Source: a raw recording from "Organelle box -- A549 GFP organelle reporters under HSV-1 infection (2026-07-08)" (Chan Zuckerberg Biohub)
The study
Live A549 human lung adenocarcinoma cells, each well carrying one GFP-tagged organelle marker, are left uninfected or given mCherry-tagged herpes simplex virus 1 at MOI 3 and imaged on a spinning-disk confocal.

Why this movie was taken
It is one of 32 infected fields (wells B2, C2) with the TOMM20 marker, alongside 18 uninfected fields (A2, D2); nobody chose it for what it shows. Top left: GFP-TOMM20 (mitochondrial outer membrane), a maximum projection that may not span the cells' whole depth. Top right: label-free phase, one plane. Bottom left: the virus's mCherry, which fills infected cells, one plane. Bottom right: Hoechst (DNA), one plane. Seven frames, at 0, 3, 6, 9, 12, 15 and 18 h after virus was added; 0.351 µm per pixel. Cells can move, divide or detach unseen between frames. Fluorescence is reduced in size, with gamma 0.7 and fixed contrast, so the brightest parts can saturate. Bleaching, drift and focus are uncorrected. Fields of one well may overlap and are not independent replicates.

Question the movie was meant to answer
What, if anything, changes in mitochondria, cell shape, nuclei and viral mCherry over 18 h after virus is added, and how does this compare with uninfected fields?

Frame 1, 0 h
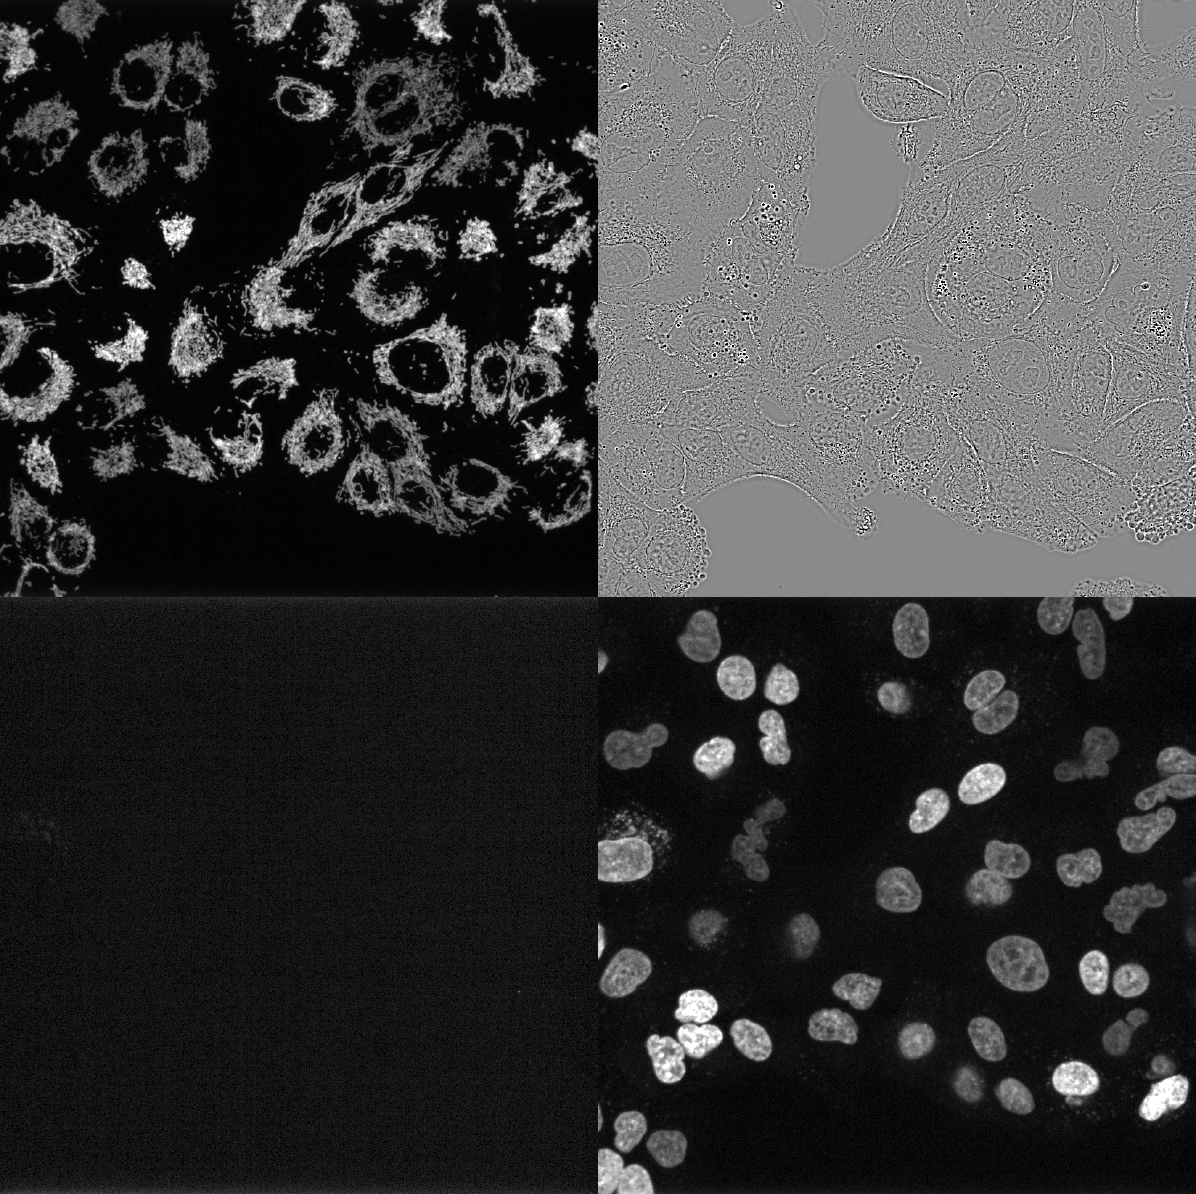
These A549 cells, a lung adenocarcinoma line, form a spread epithelial sheet with cell-free gaps. Their mitochondria normally fuse, divide and travel along microtubules; GFP-TOMM20 marks the outer membrane, where this import receptor recognises precursor proteins. HSV-1 is known to deliver its capsid to a nuclear pore and release its DNA into the nucleus, where viral genes are expressed and the genome is copied. At MOI 3, about 95% of cells would receive an infectious particle if particles were distributed randomly. The experiment asks whether mitochondrial networks, cell shape and chromatin change as viral mCherry accumulates.

At 0 h the cells show essentially no viral mCherry, as expected before viral genes are expressed, so this is the field's own baseline. It is already varied: some cells hold long mitochondrial filaments, including an elongated pair near the centre, while others pack mitochondria into crescents or dense clumps beside the nucleus. Several nuclei are lobed or constricted, and some cells carry many vesicles or droplets, so none of these features alone can later indicate infection. One large cell at the left edge has Hoechst-channel puncta around its nucleus and a trace of mCherry-channel signal there, probably autofluorescent lysosomal material rather than viral expression.

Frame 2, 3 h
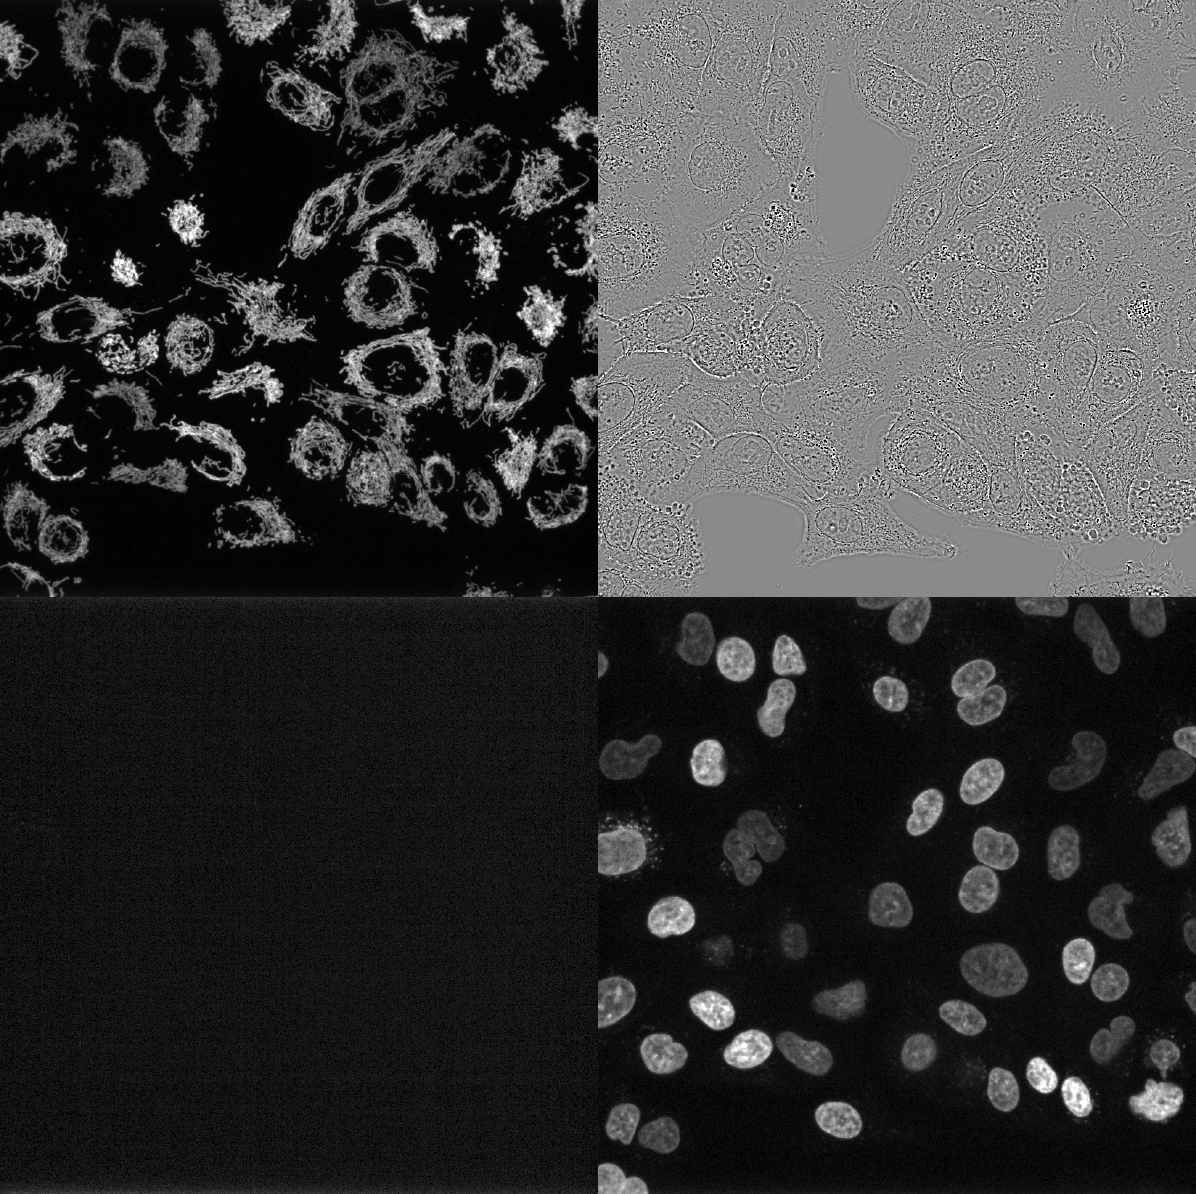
The cells are spreading, migrating and still dividing, with no sign yet of viral protein accumulating. At lower right a single bright nucleus has given way to two smaller ones side by side, about 120 and 130 µm² against 211 µm² before, so this cell has probably divided between frames. One cell has extended across the lower margin into open space, carrying its nucleus and mitochondria with it, and a tight cluster of nuclei at lower left has loosened. Several strongly lobed nuclei have become smoother or broader. Nuclei probably relax as cells flatten and the cytoskeleton redistributes force on the envelope, though a different focal plane could contribute.

Mitochondria follow these shape changes: some crescents have opened into rings or looser filaments, while two dense clumps at left persist. This shows no field-wide fragmentation or collapse.

mCherry stays at background. HSV-1 early gene expression is typically under way by 3 h, but the tagged protein may be made later, and mCherry needs time to mature, so infection is not excluded. The spreading itself looks like ordinary culture behaviour: cell-free area falls from about 13% to 9% here, and it falls over the same hours in three uninfected fields.

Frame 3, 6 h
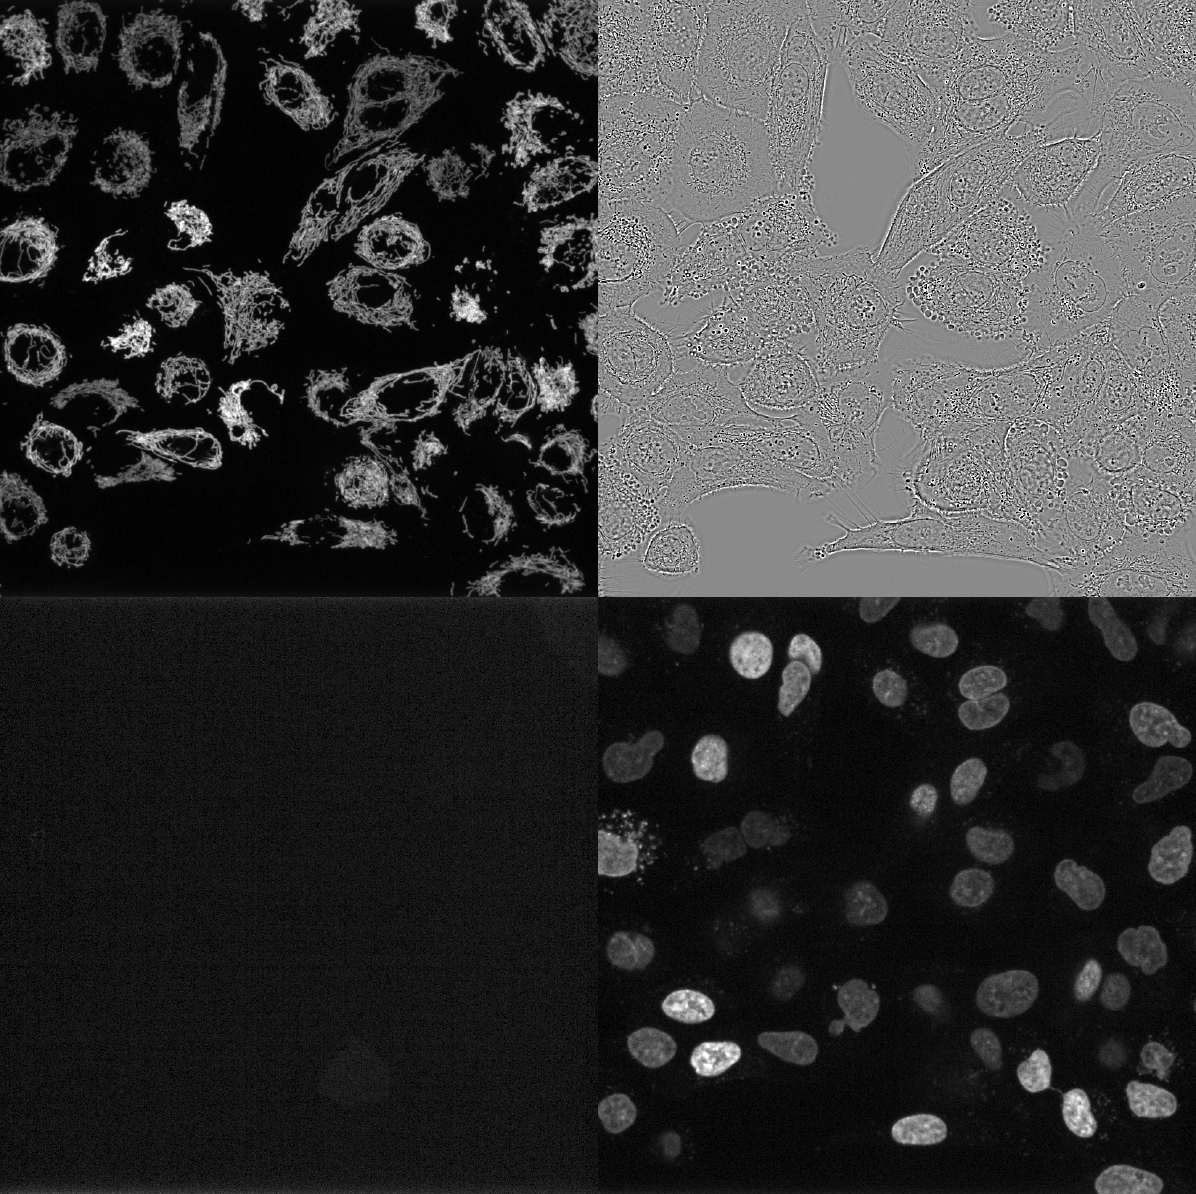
Two cells have begun to accumulate viral protein. A faint mCherry patch, absent at 3 h, fills a rounded cell above the lower gap, and a second, slightly stronger one fills a cell cut by the upper-right corner. The rounded patch matches a cell outline in phase and a dense, circular TOMM20 network. Since infecting particles probably reached most cells, so few signals suggest that cells differ in how fast they reach detectable expression, through particle dose, entry time or cell state. The rounded cell's mitochondria remain threadlike, and similar round networks were there at 3 h, so their compactness is not evidently viral.

Elsewhere mitochondria look longer or more open rather than fragmented. Both dense clumps at left have loosened into crescents or branched filaments, so that packing was reversible, though focus may sharpen threads.

The sheet keeps remodelling: the cell at the lower margin has stretched with its mitochondria, and gaps have opened beside the vesicle-rich cells. At lower right, a thin Hoechst thread seems to join the two nuclei that appeared side by side at 3 h and are now moving apart, perhaps a chromatin bridge left by an incomplete separation in that recent division.

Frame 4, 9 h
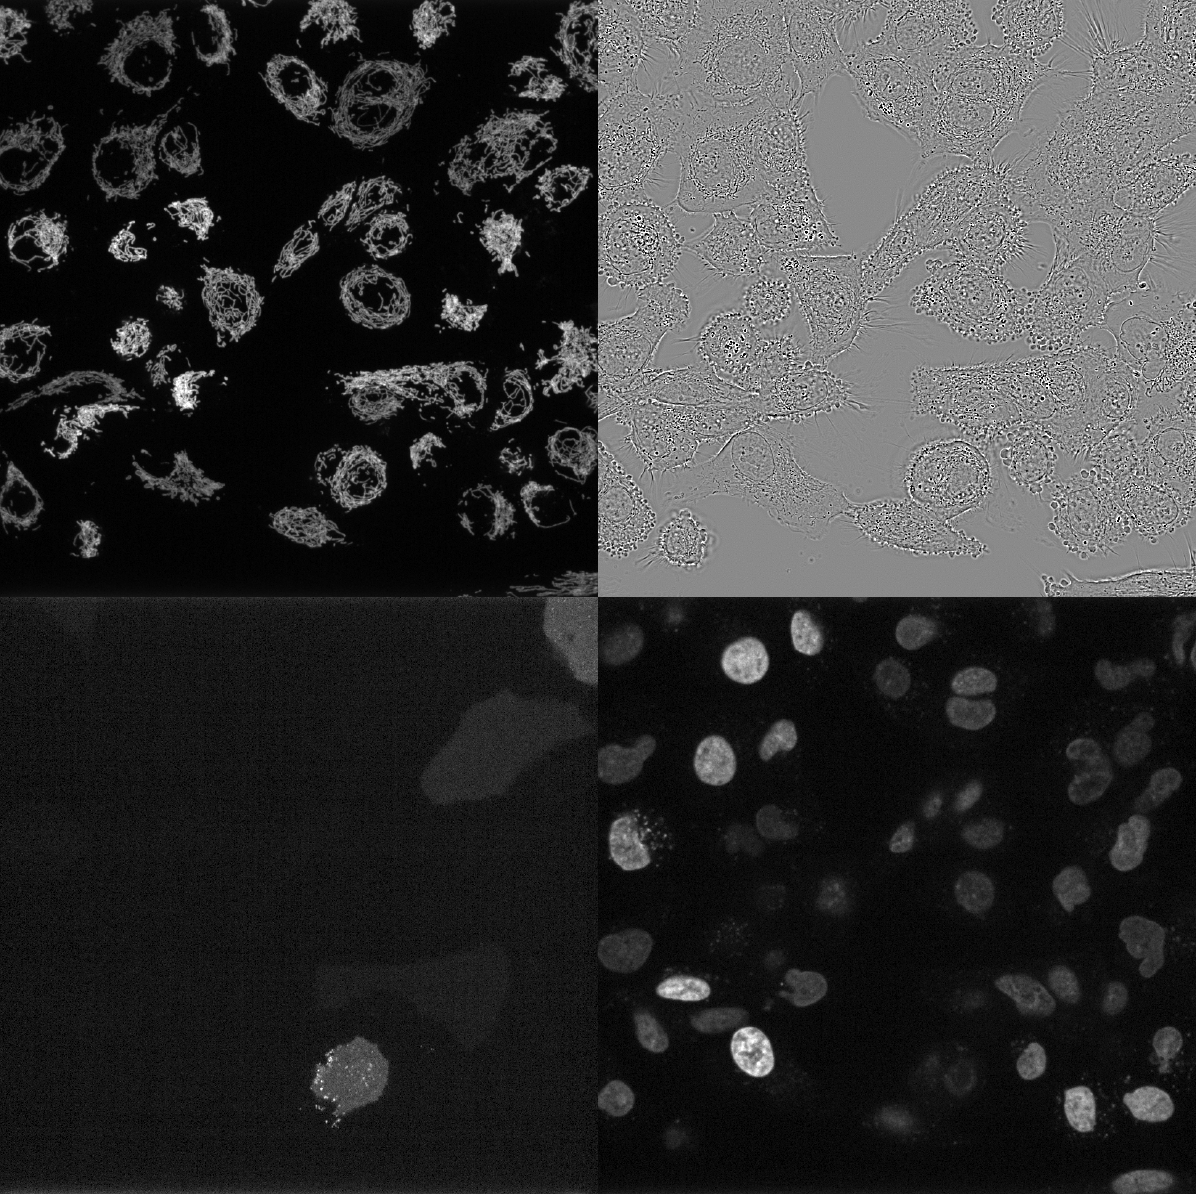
Viral protein expression is now established but staggered: the rounded cell and the upper-right corner cell have brightened strongly, and three others now exceed background clearly: a broad cell below the corner, a faint elongated one above the rounded cell and one at the upper-left edge. mCherry fills each cell to its outline, as a soluble protein would. The rounded cell also carries puncta, densest along one side; these could be viral assemblies or endosomal material, and without knowing the tagged protein I cannot say which.

Expression precedes any consistent mitochondrial collapse. The rounded cell keeps a threadlike TOMM20 ring, the broad cell spread filaments, and the faint elongated cell some of the longest threads in the field. The rounded cell's nucleus has a dim rim with a darker interior, possibly chromatin displaced by viral replication compartments, or simply a focal shift.

mCherry-negative cells change too: the lower-margin cell has retracted, and cell-free area has risen from 10% to 16%, while three uninfected fields keep closing their gaps. Retraction therefore probably belongs to infection, in cells whose mCherry is not yet detectable. Where the elongated central pair lay, three small nuclei and compact networks suggest an unseen division or a neighbour sliding in. The possible chromatin bridge is no longer visible.

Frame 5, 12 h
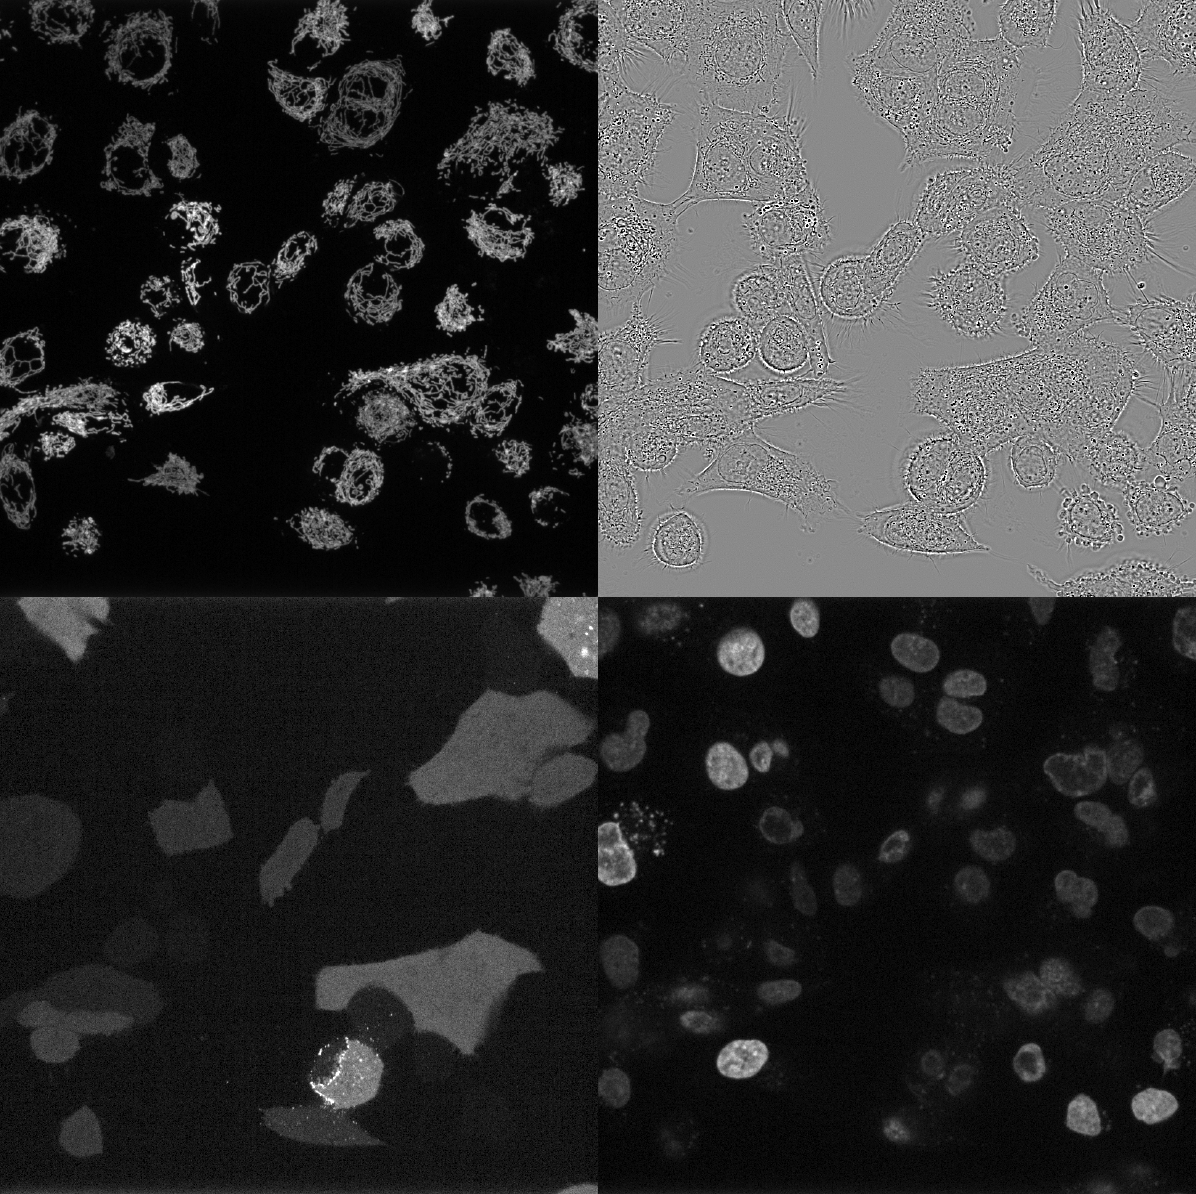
Viral expression has spread from five clear cells to roughly fifteen plain ones and about ten fainter ones, and the earlier positives have brightened. Given MOI 3 and this timing, most are probably late starters from the initial inoculum, though spread cannot be excluded. Chromatin now changes in step: nuclei of the broad upper-right cell, its smaller neighbour, one central elongated cell and the left-edge cell have Hoechst rims around darker interiors. HSV-1 replication compartments are known to push chromatin outward (PMC6832731), so that explanation gains support, though similar rims in a few mCherry-poor nuclei call for caution.

In the rounded punctate cell, puncta have gathered along its border with an mCherry-poor neighbour that has its own nucleus and TOMM20 ring. Puncta also dot the newly positive cell at the lower margin, and a few lie over the faint cell above. In other epithelia HSV-1 delivers virions to cell junctions (PMC8704881); that could be happening here if the tag marks virions.

Mitochondria respond unevenly: the broad cell's threads look shorter and scattered, while the elongated positive cell still holds long filaments. Several left-centre cells have rounded, some faintly positive, but one without detectable mCherry. Gaps now take up about 22% of the field, although uninfected sheets are nearly closed by this age, so retraction continues across cells at different stages of expression.

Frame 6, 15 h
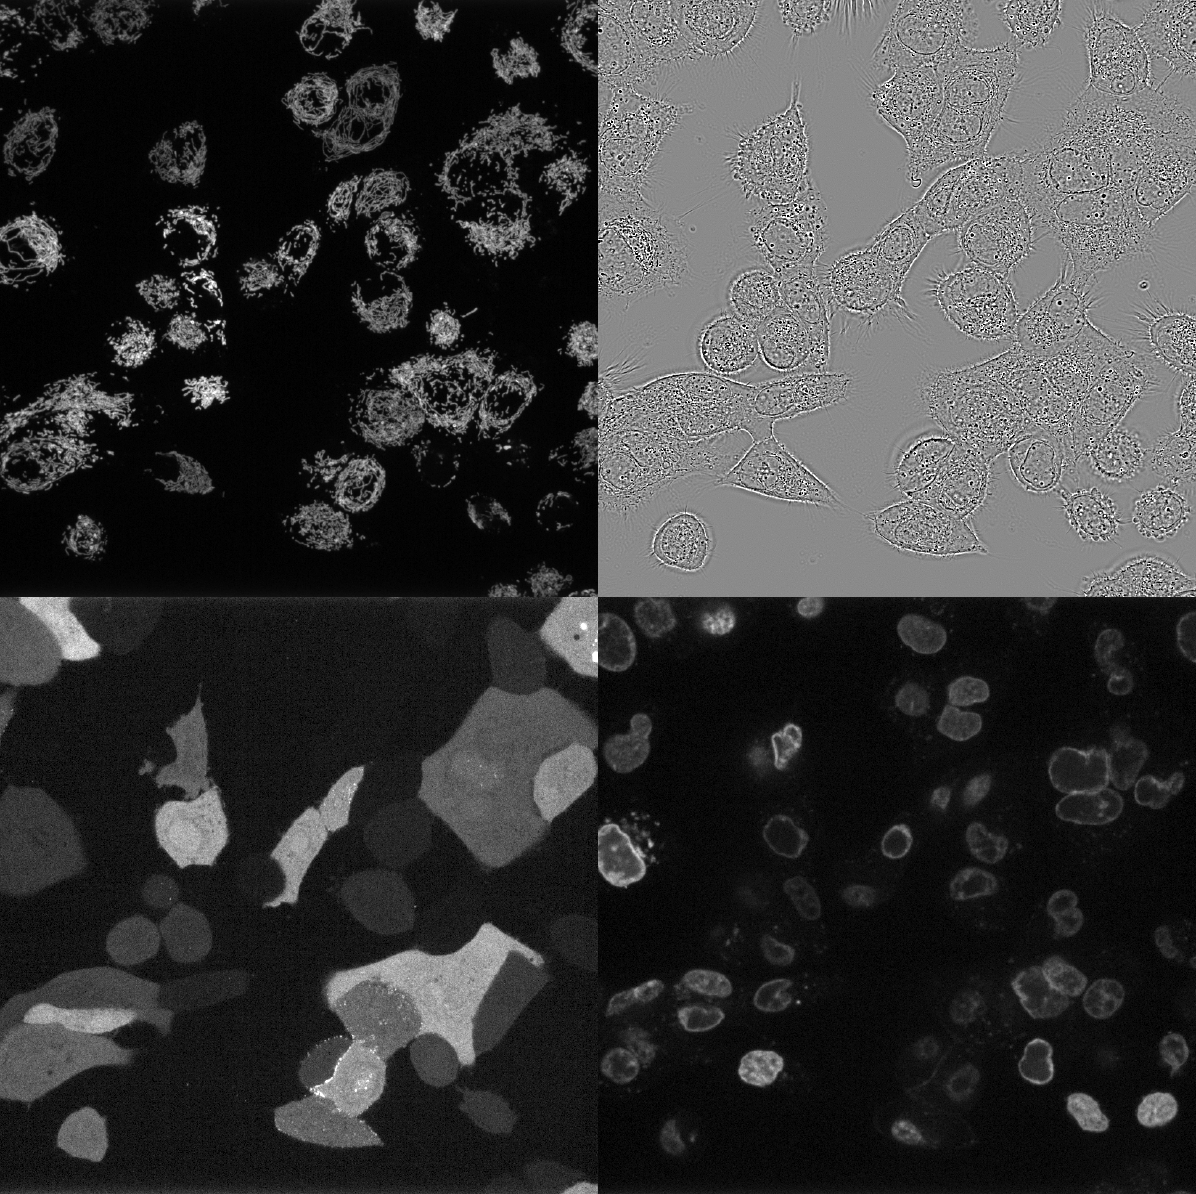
Viral expression has reached about thirty-five cells, from about twenty-five, and most earlier positives are much brighter. The mCherry-poor neighbour of the punctate cell has turned positive, and the cell above, only faint at 12 h, has brightened about eightfold and now carries puncta along its edge. These could be late starters or cell-to-cell spread, since puncta still line the shared border.

The broad upper-right cell is the exception: its cytoplasmic mCherry level has barely risen, but it now extends across the formerly negative cell below, with three clustered nuclei and intermingled TOMM20 networks. Viral glycoproteins can fuse cells, so this is possibly an early syncytium diluting its mCherry, though overlap is not excluded.

Hoechst rims around dark interiors are now widespread and sharp, while three uninfected fields show almost none, strengthening the replication-compartment reading. mCherry is enriched over such nuclei in the brightened left-centre cell and in the broad body.

Mitochondria are now shorter on average across the field, plainly so in the large lower-central positive cell, whereas an upper pair of nuclei near background mCherry keeps long filaments and evenly stained chromatin. Other positive cells retain threads, so fragmentation lags and varies.

